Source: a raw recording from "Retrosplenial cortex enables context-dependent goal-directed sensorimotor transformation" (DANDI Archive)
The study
Thirsty head-fixed mice learn to lick for water within 1 s of a 3 ms whisker deflection, but only during one of two background noises, alternating every 20 trials; licking after a 10 ms tone is always rewarded. The authors ask how context changes cortical activity flow from sensation to movement.

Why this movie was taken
It is one of many recordings, a calcium-insensitive control to compare with calcium-indicator mice. Awake mouse PB194, GFP (line inferred): changes reflect blood, movement or stray light, not calcium. One panel shows left dorsal cortex through cleared skull as dF/F minus each pixel's 25th percentile in the clip, black -2.1% to white +6.5%. Anterior right, lateral up, midline along the bottom; top right corner is outside the brain. Recorded at 100 Hz, 15 raw frames averaged per frame (0.15 s), 200 frames, 0-29.85 s; pixels 27.8 µm, enlarged 2x, lightly smoothed. No haemodynamic, motion or bleaching correction; single cells unresolved. Brown noise (whisker rewarded): whisker deflection 2.9 s, first lick ~3.6 s, water; tone 13.0 s, first lick ~14.0 s, water; whisker deflection 27.8 s, no lick response. Other movements are unlisted. Atlas positions are approximate.

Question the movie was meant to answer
Without a calcium indicator, does brightness change around stimuli, licking or at other times, and if so where and when?

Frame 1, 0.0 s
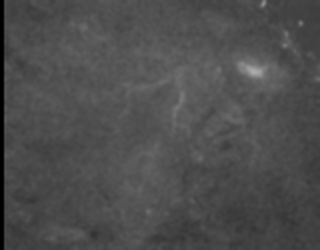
The left dorsal cortex of an awake, thirsty mouse is at rest here, 2.9 s before the whisker deflection. Its neurons presumably carry GFP, whose brightness does not follow calcium, so spiking cannot light it directly. Blood still can: haemoglobin absorbs both excitation and emitted light. From other work, active neurons make arterioles dilate within about a second, and the extra blood dims fluorescence for seconds; arousal and movement also change vessel calibre. In this task, a deflection should excite whisker somatosensory cortex, and signals then reach frontal and motor areas that drive licking. The control asks how much brightness change appears around those events without any calcium report.

Most of the cortex sits close to its own low reference level, a nearly even grey with no regional patch matching a sensory or motor area. Thin branching lines in the central cortex follow surface vessels and are slightly brighter than their reference, which could mean narrower vessels with less blood, or a small shift of the brain beneath the camera. A compact bright spot at the anterolateral edge, near the border of the exposed brain, is probably local movement or stray light. One frame cannot separate these, and it shows no response yet.

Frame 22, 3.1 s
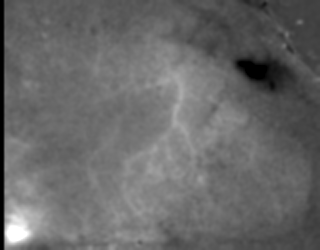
Soon after the whisker deflection at 2.9 s, the mouse probably moves, and the cortex brightens abruptly without any calcium report. Within about 0.3 s the exposed cortex rises by 1-1.5%, while the anterolateral spot flips from bright to black and the posterior-medial corner goes from dark to saturated. Opposite extremes at two edges suggest a small brain shift or blood redistributed between large veins, perhaps as the mouse braces or starts the movement leading to its first lick (~3.6 s). In other work, running onset also raises GFP brightness (PMC12119086). The rise is not confined to whisker cortex, and stimulus-evoked vasodilation would be slower and would dim the tissue.

Part of the jump reverses an earlier change: the medial cortex and posterior-medial corner had darkened abruptly between 2.1 and 2.4 s, as if veins filled, with no listed stimulus. The central vessel tree is a separate matter. It stood out by 0.6 s, fluctuated before the deflection and keeps the same contrast with its tissue through the jump, so its vessels do not take part. One trial cannot show whether the deflection triggered the jump or merely coincided with it.

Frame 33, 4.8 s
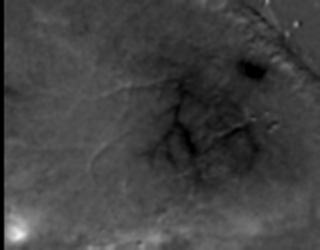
Blood volume now probably rises in the central and anterior cortex, dimming GFP as haemoglobin absorbs more light. The vessel tree that was bright at 3.1 s starts to fade against its tissue by about 3.7 s, turns dark around 4.4 s and is nearly black by 4.8 s, with a broader shadow around it. Its trunk lies laterally and branches toward the midline, as middle cerebral artery branches do, so arterial dilation is likely. The fading begins about 0.8 s after the deflection but within about 0.15 s of the first lick. Arterial dilation usually lags its cause by roughly half a second or more, so its trigger probably came before the lick and water: the deflection, arousal or the movement near 3.0 s. Licking and reward could still deepen it.

A different vessel, thickening toward the anterior midline, brightened by 3.5 s, before the first lick, stayed bright to about 4.4 s and was almost gone by 4.8 s. It is probably a vein that briefly held less blood, supporting venous redistribution. Paired bright and dark edges from 3.9 s show that the brain also shifted, probably with licking.

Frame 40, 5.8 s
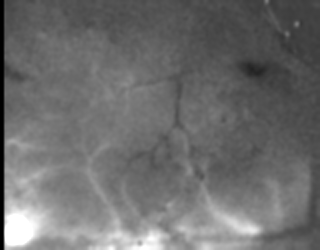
The medial veins probably empty again, and small vessels across the cortex then lose blood abruptly while the arteries stay wide, with no stimulus listed now. The tree keeps darkening and thickening until about 5.1-5.4 s, as in continued dilation. Veins running toward the midline brighten meanwhile: the anterior one is clear again by 5.1 s, dips briefly, then sharpens by 5.7 s, and a posterior one becomes clearer to 5.8 s. Less blood in them would absorb less light, perhaps because pressure changes with posture or breathing, or because swollen arteries squeeze them.

Between 5.6 and 5.8 s the tree seems to fade to thin grey lines. Mostly, though, the whole exposed cortex brightens: central tissue gains about 2% and the tree rises with it, staying about 0.3% darker than its surroundings. A step shared so widely and so fast suits a pressure change better than arterial relaxation, which usually takes longer. The paired edges at the anterolateral border vanish in the same step, so the brain probably also moved back, perhaps as licking paused. The area outside the brain stays constant, which argues against changing illumination.

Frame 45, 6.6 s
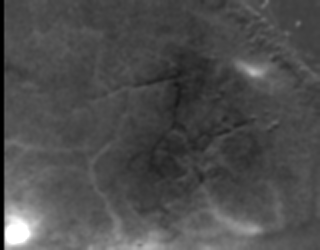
The brain probably shifts again, this time the opposite way, and blood then seems to refill the central and anterior cortex, dimming GFP without a listed stimulus. The anterolateral spot goes from dark to neutral to bright between 5.8 and 6.2 s, a reversal within 0.3 s that suits movement or stray light better than vessel dilation. Paired edges return by 6.3 s at the anterolateral border and along an anterior vessel, and strengthen to 6.6 s, but with bright and dark sides exchanged compared with 3.9-5.6 s.

The dimming is more gradual. From about 6.3 s a diffuse shadow deepens around the arterial trunk and its medial branches, while the rest of the cortex dims less. Because it spreads between vessels, extra blood in small vessels probably contributes. The trunk never stopped being slightly darker than its surroundings after 5.8 s, and the tree is dark under both directions of shift, so displacement does not decide its sign; lasting dilation is likelier. The medial veins dim by about as much as the tissue yet remain brighter than it, so they may share some of this refilling.

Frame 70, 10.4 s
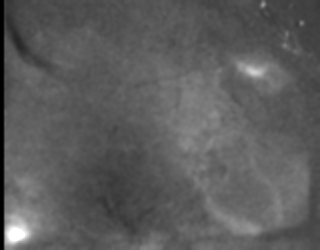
The cortical arteries probably empty and then the cortex refills more strongly than at any earlier time, though no stimulus is listed. The medial veins fill abruptly at 7.1 s, leaving the exposed cortex almost evenly dim by 7.2 s, and empty again by 7.4 s, perhaps through posture or pressure. The tissue then brightens to 8.4 s with its arterial tree bright, as if holding less blood. From 8.9 s it falls by at least 3.5% in about 0.6 s. The tree is dark by 9.2 s, and from 9.3 to 9.6 s its branches and the tissue between them merge into one black block that includes lateral cortex, while anterior cortex is largely spared. That territorial pattern suggests arterial dilation plus extra blood in small vessels, perhaps after the movement near 7.8 s, though so fast a fall suggests pressure contributes. By 10.4 s lateral cortex has cleared and a shadow lingers medially; this clearing is also fast for arterial relaxation.

Paired edges are strong at 8.4 s with a bright tree and weak by 9.3 s with a black one, so displacement does not explain the darkness. The anterolateral spot's brief reversal at 7.8 s suggests movement. A curved posterolateral band is dark by 8.6 s and persists, possibly a filling vein.

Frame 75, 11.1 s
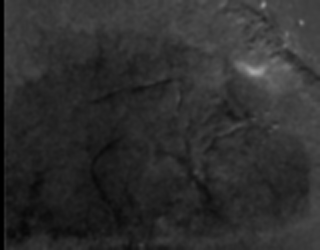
Blood probably refills the medial veins and most of the exposed cortex, abruptly at the end and with no listed stimulus. The central shadow first broadens toward lateral cortex from 10.5 to 10.9 s, suggesting more blood in small vessels. The anterior and posterior veins meanwhile stay or become bright, hence relatively empty, until 10.8 s. They fade by 10.9 s and are dark at 11.1 s, while the saturated posterior-medial corner, perhaps near a large venous sinus, collapses too. Such a shared reversal within about 0.3 s suits a venous pressure change from posture or straining better than arterial dilation.

Paired edges appear along the anterolateral border and anterior vessels at 11.1 s, so the brain also shifts and sharpens some lines. The area outside the brain does not dim, which argues against falling illumination. The posterolateral band disappears as the medial veins darken; if it is a vein, it empties as they fill, but displacement could also explain it.

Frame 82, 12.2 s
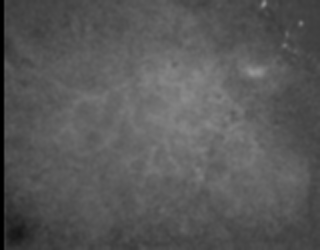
Blood probably drains from the small vessels across most of the exposed cortex, letting more GFP light escape, almost a second before the tone. The brain first settles: by 11.3 s the paired edges at the anterolateral border are gone and the dark medial veins have faded. The veins partly return at 11.4 s, so displacement or brief pressure swings shaped their darkness. The tissue then brightens progressively until 12.2 s, most strongly in central and lateral cortex and also between visible vessels, while the area outside the brain stays nearly constant. Thin branches in the central cortex become faintly bright from about 11.8 s, as if arteries are narrowing after the strong filling at 9.3-9.6 s, although a fall in venous pressure could contribute.

The posterior-medial corner lightens briefly at 11.3 s and darkens again at 11.4 s, in step with the anterior medial vein, so the two probably share a venous pressure swing. The corner then ends dark against the general rise, perhaps because a large sinus there refills.

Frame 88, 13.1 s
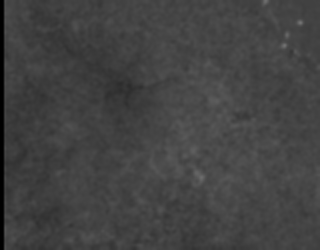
Blood probably refills small vessels across the exposed cortex, reversing the drainage that ended at 12.2 s and dimming GFP again. The tissue darkens steadily from about 12.4 s, also between visible vessels, while the area outside the brain barely changes. Because most of this precedes the tone at 13.0 s, the tone cannot have started it; spontaneous vasomotion, arousal or preparatory movement could.

A lateral arterial branch is faintly bright until about 12.6 s, turns dark by 12.9 s, and by 13.1 s a small shadow surrounds its branch point. This fits early local dilation, as just before the strong filling at 9.3-9.6 s, though nothing yet shows it will grow.

The anterior medial vein darkens briefly, most at 12.4 s, with paired edges nearby, so a small shift or venous pressure swing probably interrupts the slower trend. The anterolateral spot persists through 12.9 s, then vanishes by 13.1 s as the posterior-medial corner returns toward grey, suggesting movement around the tone; one trial cannot show that the tone caused it.

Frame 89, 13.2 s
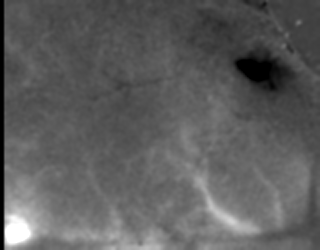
The mouse probably makes an abrupt movement about 0.2 s after the tone, and blood leaves the medial veins as the brain shifts slightly. Within one 0.15 s step, the posterior-medial corner goes from dim to saturated, the anterolateral spot turns black and most of the cortex brightens. This closely repeats the jump after the whisker deflection at 3.1 s. A startle or preparatory movement common to both cues is a good guess, since the first lick is still about 0.8 s away; similar edge flips without a listed stimulus keep coincidence possible.

The veins running to the anterior midline become bright along their length, mostly without a dark partner edge, so emptying fits better than displacement alone. Fine edges along the anterolateral border still indicate some shift. The lateral arterial branch stays thin and dark while its surrounding shadow fades, so the dilation suspected at 13.1 s has not grown. The rise is too fast for tone-evoked dilation, which would also dim the tissue.

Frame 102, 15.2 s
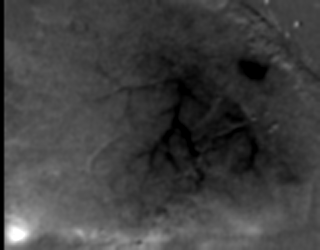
The cortical arteries now probably dilate and fill the central and anterior cortex with blood, after a phase in which the brain surface held less. The medial veins empty further until about 13.8 s, just before the first lick (~14.0 s), brightening to saturation near the midline, and the central arterial branches brighten too. The tree begins to fade against its tissue by about 13.9 s, turns dark by 14.6 s and is thick and black by 15.2 s within a spreading shadow, while the veins fade, probably as they refill.

Paired edges appear by 13.8 s and remain through 15.2 s as the tree goes from bright to black, so displacement alone cannot explain the darkening.

The sequence and territory closely match the whisker trial: venous emptying, then arterial fading 0.7-0.8 s later, starting within about 0.15 s of the first lick. Such an early start leaves little time for licking or water to begin it, and the shared pattern argues against whisker-specific input. Arousal or movement that starts with the cue is likelier, with licking and reward perhaps prolonging it. The filling at 9.3-9.6 s, in a territory that only partly overlaps, had no listed stimulus.

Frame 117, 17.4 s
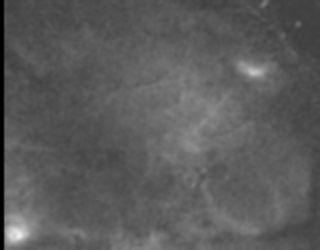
The cortical arteries probably hold their peak dilation while small vessels begin to drain, and then relax. By 15.6 s, about 2.6 s after the tone and 1.6 s after the first lick, the trunk, its branches and the tissue between them merge into one black region, while posterior branches darken later than the trunk. Dilation spreading along the tree would explain that order, although in other work evoked dilation travels upstream, from small arterioles into pial arteries (PMC7481125). The shadow then shrinks back to a sharp tree, which is darkest relative to its tissue at 15.9-16.2 s, fades progressively from 16.4 s and is nearly gone by 17.1 s. Tissue clears before the arteries, and medial tissue clears slightly after the trunk, by about 0.15 s.

The paired edges largely vanish and the anterolateral spot turns bright by 15.9 s, yet the tree stays black, so this darkness is mainly blood, not displacement. The anterior medial vein stands out around 16.2-16.6 s, then fades. By 17.4 s central cortex is brighter than its surroundings, probably through low blood volume in small vessels; the arteries themselves barely stand out, so they are not clearly narrower than before the tone.

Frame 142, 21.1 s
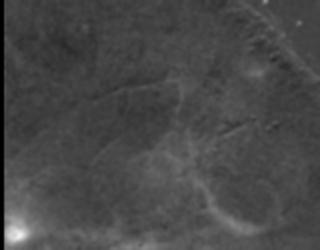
The medial veins probably fill and empty repeatedly while the mouse is fairly still, then empty abruptly in a spontaneous movement. The anterior medial vein and posterior-medial corner brighten together at 18.0 s, fade by 18.6 s, return at 19.2 s and fade by 20.0 s. The anterolateral spot changes little until 20.4 s, so these swings suit venous pressure, perhaps from breathing or posture, better than displacement.

The brightest tissue moves from central cortex to the medial branch ends by 18.6 s and stays there through 20.6 s. Those branches cleared last, so their vessels are probably narrowing late.

Movement probably resumes at 20.6-20.7 s: the vein and corner darken briefly, the spot turns black and paired edges appear. By 20.9 s the corner saturates and the vein shines along its length with few paired edges, repeating the jumps after the deflection and the tone, now with no listed stimulus. That weakens the startle reading at 13.2 s. The veins fade again by 21.0 s. At 21.1 s the spot is bright and the paired edges return with their sides exchanged, so the brain has swung the other way. The tissue dims, but thin bright arterial lines do not yet indicate dilation.

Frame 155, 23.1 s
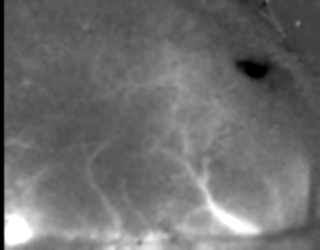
The medial veins probably empty abruptly again, as after the whisker deflection, after the tone and at 20.9 s, and for the second time with no listed stimulus. Between 22.8 and 23.1 s the anterior medial vein goes from dark to saturated, the posterior-medial corner from black to saturated, and the anterolateral spot from bright to black. A spontaneous movement that changes venous pressure is likely. The vein brightens along its length and finer tributaries appear with few paired edges, so displacement alone fits poorly.

A slower exchange comes first. After another brief venous brightening at 21.3 s and a small shift at 21.6 s, central and medial tissue dims to about 22.2 s as the veins fade. The arterial branches lose their bright outline and turn slightly darker than the tissue by 21.9 s, so blood probably fills them weakly, together with small vessels and veins. This comes 1.2-1.4 s after the movement near 20.7 s, so it may be a weaker version of the fillings after the two cues, although no black tree forms. Lateral and central tissue then brightens until 22.8 s along with the thin arterial branches, probably as vessels there narrow or drain, while the medial veins remain full.

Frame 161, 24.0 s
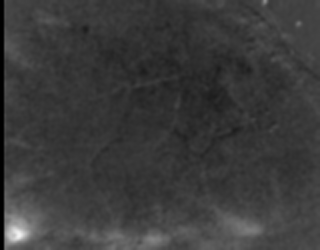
Blood probably stays out of the medial veins for about 0.8 s while small vessels refill, then returns to the veins abruptly as the brain shifts. The posterior-medial corner stays saturated to 23.9 s, and although the anterior vein narrows, another beside it and the posterior branches become clearer from about 23.3 s. The cortex meanwhile dims steadily, with central tissue staying brightest longest. The area outside the brain hardly changes, and no black arterial tree forms, so strong arterial dilation is not evident.

Between 23.9 and 24.0 s the veins fade, the corner shrinks and the anterolateral spot disappears. A held posture or strain being released would fit, with paired edges on an anterior vessel confirming some displacement.

The spot had grown until about 23.6 s while the veins were bright. That gradual growth makes opposite filling of a vein at the anterolateral border more plausible than I allowed earlier, though sustained movement also fits.

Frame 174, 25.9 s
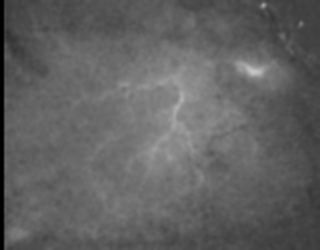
Blood probably leaves the arterial tree and small vessels of the central and lateral cortex, letting more GFP light escape almost 2 s before the next whisker deflection. From 24.9 to 25.6 s the trunk and its branches brighten only faintly while the tissue stays dim. By 25.9 s the tree stands out sharply and the tissue between its branches brightens too, but the area outside the brain does not. Spontaneous arterial constriction could explain the slow start; the final step, within about 0.3 s, suggests a pressure change as well. The anterolateral spot holds steady and few paired edges appear, so displacement explains little of it.

Earlier, the anterior medial vein, posterior-medial corner and spot all darken by 24.3 s; the corner and spot are bright again by 24.6 s, probably through brief straining or movement. Because these two edges darken and brighten together here, the opposite filling I suggested at 24.0 s is not a fixed relationship.

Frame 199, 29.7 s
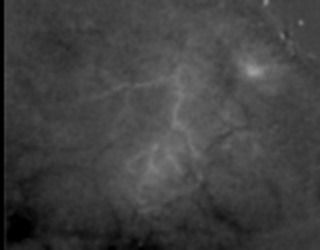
The mouse does not lick to this whisker deflection, and its cortical arteries show no strong dilation. At 29.7 s, 1.9 s after the deflection, the arterial tree is still bright against its tissue; at the same delay in the licked whisker trial it was nearly black. The arteries stood out about equally before both deflections, so their starting width does not explain the difference. The edges do not flip either: the anterolateral spot stays bright, so the mouse probably keeps fairly still. This supports movement, licking, reward or arousal over whisker input alone as the cause of the earlier filling, but one miss cannot prove it.

Small vessels do exchange blood. The tissue dims to about 27.0 s, brightens again to 28.1 s and dims by about 1% by 28.4 s, while the arteries hardly change. Blood probably fills the medial veins as well. The posterior-medial corner fades by 27.2 s and takes one quick step to dark at 27.9 s, as does the anterior medial vein. The fading began before the deflection, so the deflection did not start it, and the step may be coincidence. The vein lightens at 28.1 s and near 28.5 s but is dark again by 28.8 s, while tissue at the medial arterial branch ends remains brightest, as near 18.6 s.

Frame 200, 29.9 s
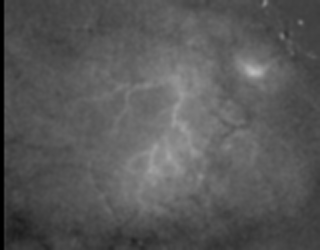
Blood probably leaves the medial veins and small vessels within the final 0.15 s step, about 2 s after the unlicked whisker deflection. The dark anterior medial vein almost disappears, the posterior-medial corner lightens from black, and the tissue between vessels brightens, most in central and lateral cortex, while the area outside the brain does not. A quick release of venous pressure, perhaps with a breath or posture change, fits better than arterial constriction. The anterolateral spot brightens and sharpens into a crescent and an anterior vessel changes outline, so a small shift contributes. The recording ends here, so whether the change lasts is unknown.

The arterial tree is still bright, so the strong filling seen in both licked trials remains absent. Across the clip, GFP brightness changed by several percent without a calcium report: fast around movement-like shifts, slower over arterial territory, and often without a listed stimulus.

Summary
GFP in this cortex does not report calcium, so blood and movement probably set its brightness: haemoglobin absorbs the light, and fuller vessels look darker. Two vascular systems behave differently. Medial vessels, probably veins, empty or fill within 0.15-0.6 s, often as the anterolateral spot or posterior-medial corner flips, which suggests movement and venous pressure. They brighten abruptly, with the spot turning black, at 3.0-3.6, 13.2, 20.7-20.9 and 23.1 s, and darken near 11.1 and 27.9 s. A laterally rooted tree, probably middle cerebral artery branches, changes more slowly. It begins to fade within about 0.15 s of both first licks, is darkest near 5.3 s after the licked whisker deflection and near 15.6-16.2 s after the licked tone, and clears by about 17.1 s. Dark phases at 6.6-7.1 and 9.3-9.6 s have no listed stimulus; the latter is as deep and reaches further into lateral cortex. Brightening near 12.2 and 25.9 s suggests less blood in small vessels and arteries. After the unlicked deflection at 27.8 s, the tree stays bright to the end while medial veins darken, then recover partly. The brain also shifts: paired edges point one way after both licked cues and the opposite way at 6.3-9 s, without deciding whether the tree is dark.

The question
Yes: GFP brightness changes by several percent without a calcium indicator. Fast brightening follows the first deflection (3.0-3.6 s) and the tone (13.2 s), strongest in medial veins and at the posterior-medial corner, with the anterolateral spot turning black. The same pattern at 20.7-20.9 and 23.1 s has no listed stimulus. Slower darkening of the central arterial territory follows both licked cues (darkest 5.3 and 15.6 s), but also occurs at 6.6-7.1 and 9.3-9.6 s. After the unlicked deflection neither pattern appears by 29.9 s. In another recording of this mouse, a licked tone repeats both patterns and two unlicked deflections do not bring the venous jump; another GFP mouse shows both without a lick or a listed stimulus. The movie clearly shows that changes occur, where and when, but only partly links them to events: there are three trials, movement is unmeasured, and deflection, licking and water are inseparable.

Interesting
1. The medial veins brighten first and the arterial tree darkens about 1.2-1.5 s later, across the whole clip. I am fairly sure of this order. In mice starting to run, large draining veins also lose blood before arteries gain it, perhaps because raised intracranial pressure squeezes them and makes space (PMC11931294). That cause is a guess here. Two-photon imaging of vessel diameter with intracranial pressure recording could test it.

2. The venous jump recurs with a similar layout four times, twice without a listed stimulus, and each time central tissue dims within about 2.4 s, strongly only after the two licked cues. A stereotyped movement is likely, with cue arousal, licking or reward perhaps adding to the filling. Face and body video, with breathing and chest pressure recordings, over many trials would test it.

3. Arterial fading starts too close to the first lick for licking or water to be its likely trigger. I am moderately sure, because small shifts begin at the same time. Aligning many trials to first movement, cue and lick, with motion correction and two-wavelength reflectance, could separate them.

